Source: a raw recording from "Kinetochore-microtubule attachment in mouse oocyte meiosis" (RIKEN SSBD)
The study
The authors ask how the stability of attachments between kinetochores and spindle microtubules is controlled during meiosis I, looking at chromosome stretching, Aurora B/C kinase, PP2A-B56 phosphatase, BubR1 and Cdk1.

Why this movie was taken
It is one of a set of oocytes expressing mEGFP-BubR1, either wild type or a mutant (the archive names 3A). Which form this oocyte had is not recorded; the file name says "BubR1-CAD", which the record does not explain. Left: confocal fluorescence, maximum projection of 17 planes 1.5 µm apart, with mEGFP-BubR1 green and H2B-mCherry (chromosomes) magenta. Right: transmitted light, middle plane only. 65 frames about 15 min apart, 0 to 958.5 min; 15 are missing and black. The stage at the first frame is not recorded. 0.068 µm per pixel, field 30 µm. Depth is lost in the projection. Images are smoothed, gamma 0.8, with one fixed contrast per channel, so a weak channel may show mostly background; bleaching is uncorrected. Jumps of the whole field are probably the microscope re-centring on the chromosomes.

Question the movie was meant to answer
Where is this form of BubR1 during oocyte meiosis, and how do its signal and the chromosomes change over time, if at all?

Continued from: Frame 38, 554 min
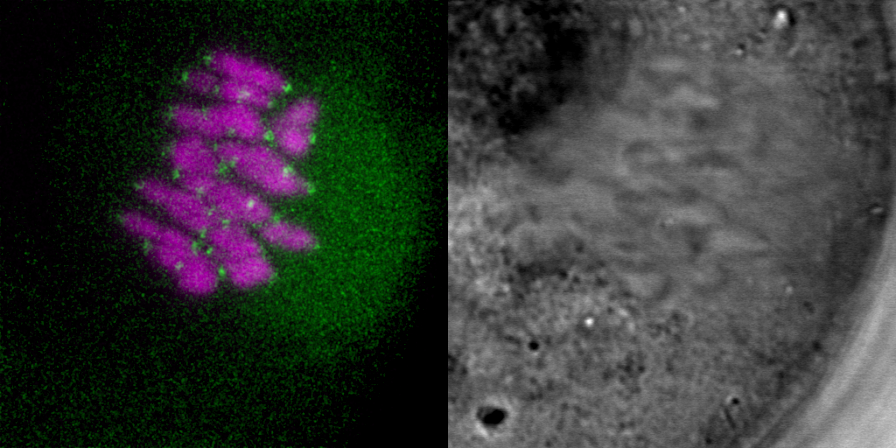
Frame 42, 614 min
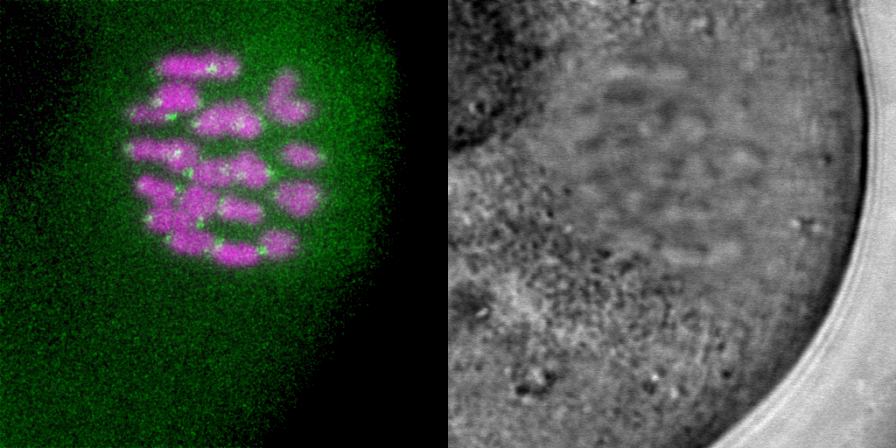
The oocyte is still in metaphase I, with its spindle probably rolling again and no homologue separation visible. By 584 min the bivalents remain elongated and staggered, with bright mEGFP-BubR1 foci at many ends. By 614 min most look shorter and better separated: about 17 H2B-mCherry bodies fill a disc-like area roughly 13 by 14.5 µm, resembling the near face-on plate at 494 min. Most of the turn falls in the second half. The right-hand row beside the cortex is no anaphase set, as it contains only four or so bodies.

That row includes a V-shaped bivalent, probably the crosswise one seen at 554 and 584 min, so its attachments may remain abnormal. The oocyte edge now lies about 6 µm from the chromosomes, against 8 µm, but rolling could mimic migration.

BubR1 foci look weaker against a stronger, more even haze. End-on kinetochores overlapping chromatin could explain this, as at 464 min, so true loss is unproven. Roughly ten hours after envelope breakdown, chiasmata still appear to hold homologues together.

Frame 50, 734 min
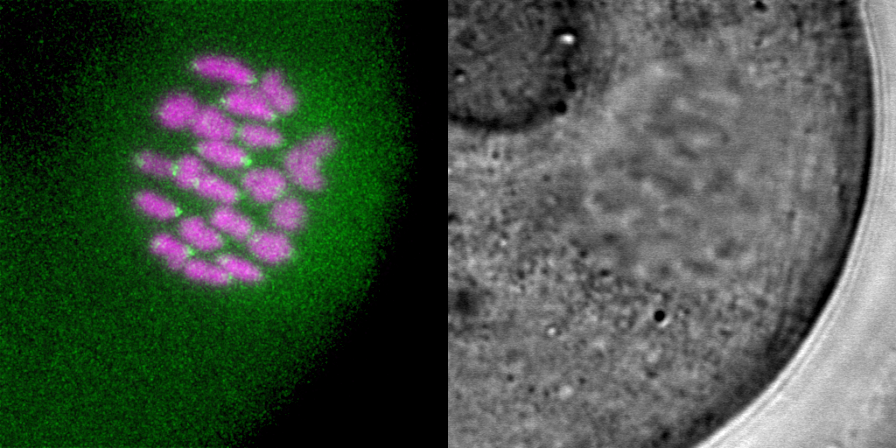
The oocyte remains held in metaphase I, nearly 12 hours after envelope breakdown, and no homologues have separated. At 734 min about 20 separate H2B-mCherry bodies can be counted, the number expected for intact bivalents, and the area they cover has not fallen as it would if half the chromosomes had left in a polar body. In other work, mouse oocytes pass through anaphase I to metaphase II at about 7 to 9 hours (PMC9747930), and two sibling oocytes from this series parted their homologues about 7 and 8.5 hours after envelope breakdown, so this one looks delayed. Persistent checkpoint signalling, effects of the expressed BubR1 or imaging stress could each be responsible.

The bivalents keep their relative places while their shared axis rocks back and forth by 20 to 30°, so the spindle probably turns as a unit. The chromosomes stay about 6 µm from the oocyte edge, giving no sign of further approach. The V-shaped bivalent persists at the cortex-facing side, with mEGFP-BubR1 briefly visible inside its notch at 659 min, so its attachments may still be abnormal.

BubR1 foci brighten to a local high at 659 min, so orientation or depth probably contributed to their weakness at 614 min. By 734 min the brightest have lost about a quarter while H2B-mCherry and the haze hold or rise. That favours some release from kinetochores over bleaching, though tilt could contribute, and several foci remain.

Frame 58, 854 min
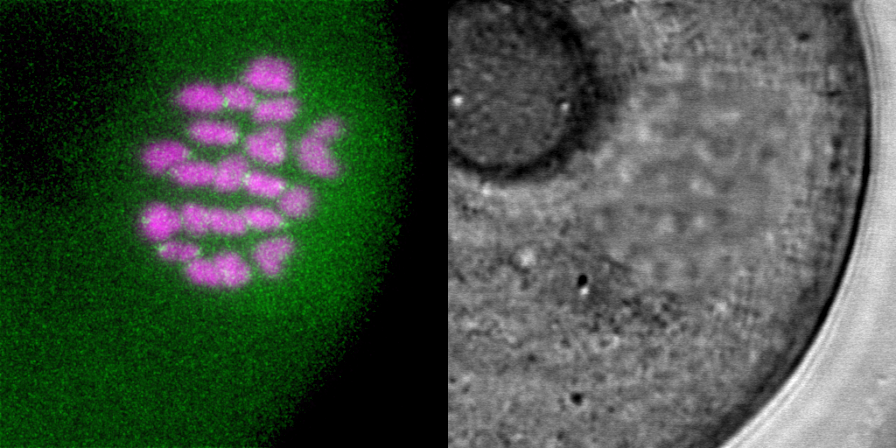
The oocyte is still held in metaphase I, nearly 14 hours after envelope breakdown, making the delay more pronounced. About 20 H2B-mCherry bodies remain at 854 min, as expected for intact bivalents. Some line up end to end, but where mEGFP-BubR1 is visible between two bodies, this fits kinetochores of neighbouring bivalents meeting better than homologues that have parted.

The bivalents' shared axis swings by about 20° between 734 and 749 min and then rocks by only about 10°, so the spindle still turns or tilts largely as a unit. Its distance from the cortex, about 5 to 7 µm, is essentially unchanged. The V-shaped bivalent persists without clear foci, but its dim chromatin suggests it may be deep or out of range, so its attachments stay uncertain.

BubR1 foci become distinct again between 779 and 809 min, so part of the fading at 734 min was reversible, perhaps through orientation. The recovery is incomplete, reaching about 90% of the 659 min level, and by 854 min the brightest foci are below 60% of it. H2B-mCherry and the haze have not dimmed, so a downward trend in kinetochore BubR1 is likely beneath the fluctuations. Whether the checkpoint is sustaining the arrest remains open.

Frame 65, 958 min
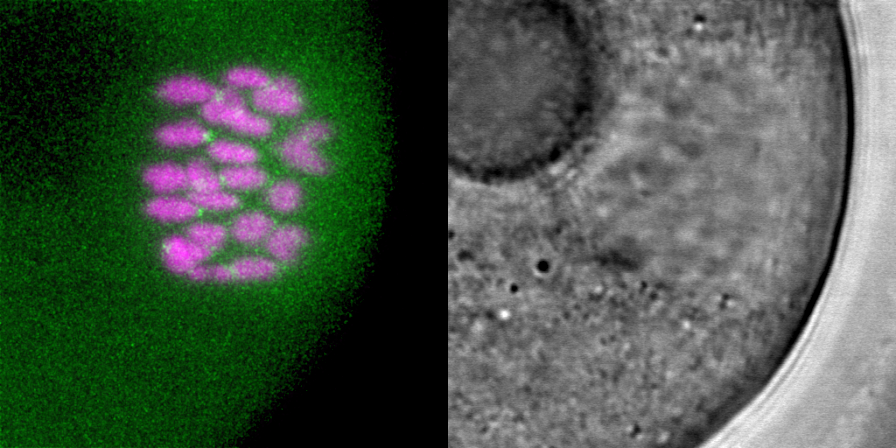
The oocyte ends the movie still in metaphase I, about 15.5 hours after envelope breakdown, with no homologue separation and no polar body in view. About 20 H2B-mCherry bodies persist, rearranging modestly, and the chromosomes stay about 5 µm from the cortex. The V-shaped bivalent remains at the cortex-facing side.

mEGFP-BubR1 foci recover partly from 869 to 899 min but stay dimmer than at 779 to 809 min, and by 958 min few are clear. The brightest now carry about a third of the signal they had at 255 min, although H2B-mCherry is at least as bright and the haze is higher. Bleaching or overall dimming therefore fits poorly, and the chromosome group keeps much the same outline and axis since 869 min, so tilt is not an obvious cause of the last fall. A lasting, partial decline at kinetochores is the better reading, although haze and depth limit its size.

Several elongated bivalents show a focus mainly at the end nearer the group's centre. Anaphase chromosomes would normally lead outward with their kinetochores, so this argues against separation; uneven BubR1 loading or depth could hide the other end.

This BubR1 thus stays detectable on some kinetochores throughout the delay, possibly those with incompletely stable attachments. Whether it sustains the arrest, or defective stabilisation or stress does, cannot be decided here.

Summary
In this oocyte, meiosis resumed when the nuclear envelope broke down between 15 and 30 min, probably driven by Cdk1. Its chromatin condensed into bivalents, and BubR1 appeared on kinetochores from 45 min. By 90 min the bivalents had spread around a probable ball of unlabelled microtubules, with many kinetochores facing inward. Between 150 and 225 min most turned to face opposite ends of a shared axis, as expected if the ball became a bipolar spindle; control mouse oocytes bipolarise about 2.4 hours after envelope breakdown (PMC4319955). Uneven stretching suggested opposed pulling. Congression lagged: a loose belt formed by 315 to 329 min, and an approximate plate was seen at 479 to 524 min, when one bivalent spanned nearly 8 µm between its foci. From about 344 min, BubR1 began an uneven decline on kinetochores. The spindle rolled or rocked and lay near the cortex, but cell rotation prevents a firm claim of migration. About 20 bodies, probably intact bivalents, remained at 958 min, roughly 15.5 hours after envelope breakdown, without visible anaphase or a polar body.

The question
The movie answers this largely for location and partly for change. This BubR1 was weakly cytoplasmic and kept out of the nucleus at 0 and 15 min, gathered as a haze around the chromosomes by 30 min and marked kinetochores from 45 min. It stayed bright at both ends of oriented bivalents to about 329 min, so orientation alone did not remove it. Foci then weakened as the belt tightened, with partial recoveries (around 659, 779 to 809 and 869 to 899 min), each lower than the last. At 958 min the brightest foci were at about a third of their 255 min level, while H2B-mCherry was undimmed and the haze higher. Bleaching is therefore a poor explanation, and a partial, lasting decline on kinetochores is likely, though tilt, depth and haze affect its size. Chromosomes condensed, oriented and congressed but did not separate. Among three siblings, two parted homologues about 7 and 8.5 hours after envelope breakdown, and one stayed in metaphase I and also lost part of its focal signal. Because no oocyte's BubR1 form is recorded, its effect on attachment or arrest remains unresolved.

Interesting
1. A bivalent probably lost opposite-pole orientation at 255 min, regained it by 285 min and congressed by 329 min. Attachments may be released and corrected. Confidence is moderate to low, because depth rotation and identity are uncertain. Faster three-dimensional kinetochore tracking with labelled microtubules, with and without Aurora B/C inhibition, would test this.

2. Anaphase failed to appear although most bivalents were aligned and kinetochore BubR1 had fallen, while a V-shaped bivalent persisted at the cortex-facing side. The delay is clear; its link to that bivalent is a guess, since imaging stress or BubR1 expression could explain it. In other work a single bivalent can keep the checkpoint active in mouse oocyte halves (PMC3220673). Unimaged and uninjected controls, a securin or cyclin B reporter and Mps1 inhibition would separate these.

3. Diffuse BubR1 in the cytoplasm is about three times stronger at 958 min than at 150 or 255 min, which bleaching cannot explain. Continued synthesis could raise the soluble pool, and the haze around the chromosomes also rose in the sibling that stayed in metaphase I. However, this oocyte's cytoplasmic level was flat from 255 to 464 min and had risen after the spindle rolled near the cortex, so optics probably contribute and confidence is moderate to low. Whole-oocyte intensity measurements beside an inert mEGFP control, with a translation block, would test it.

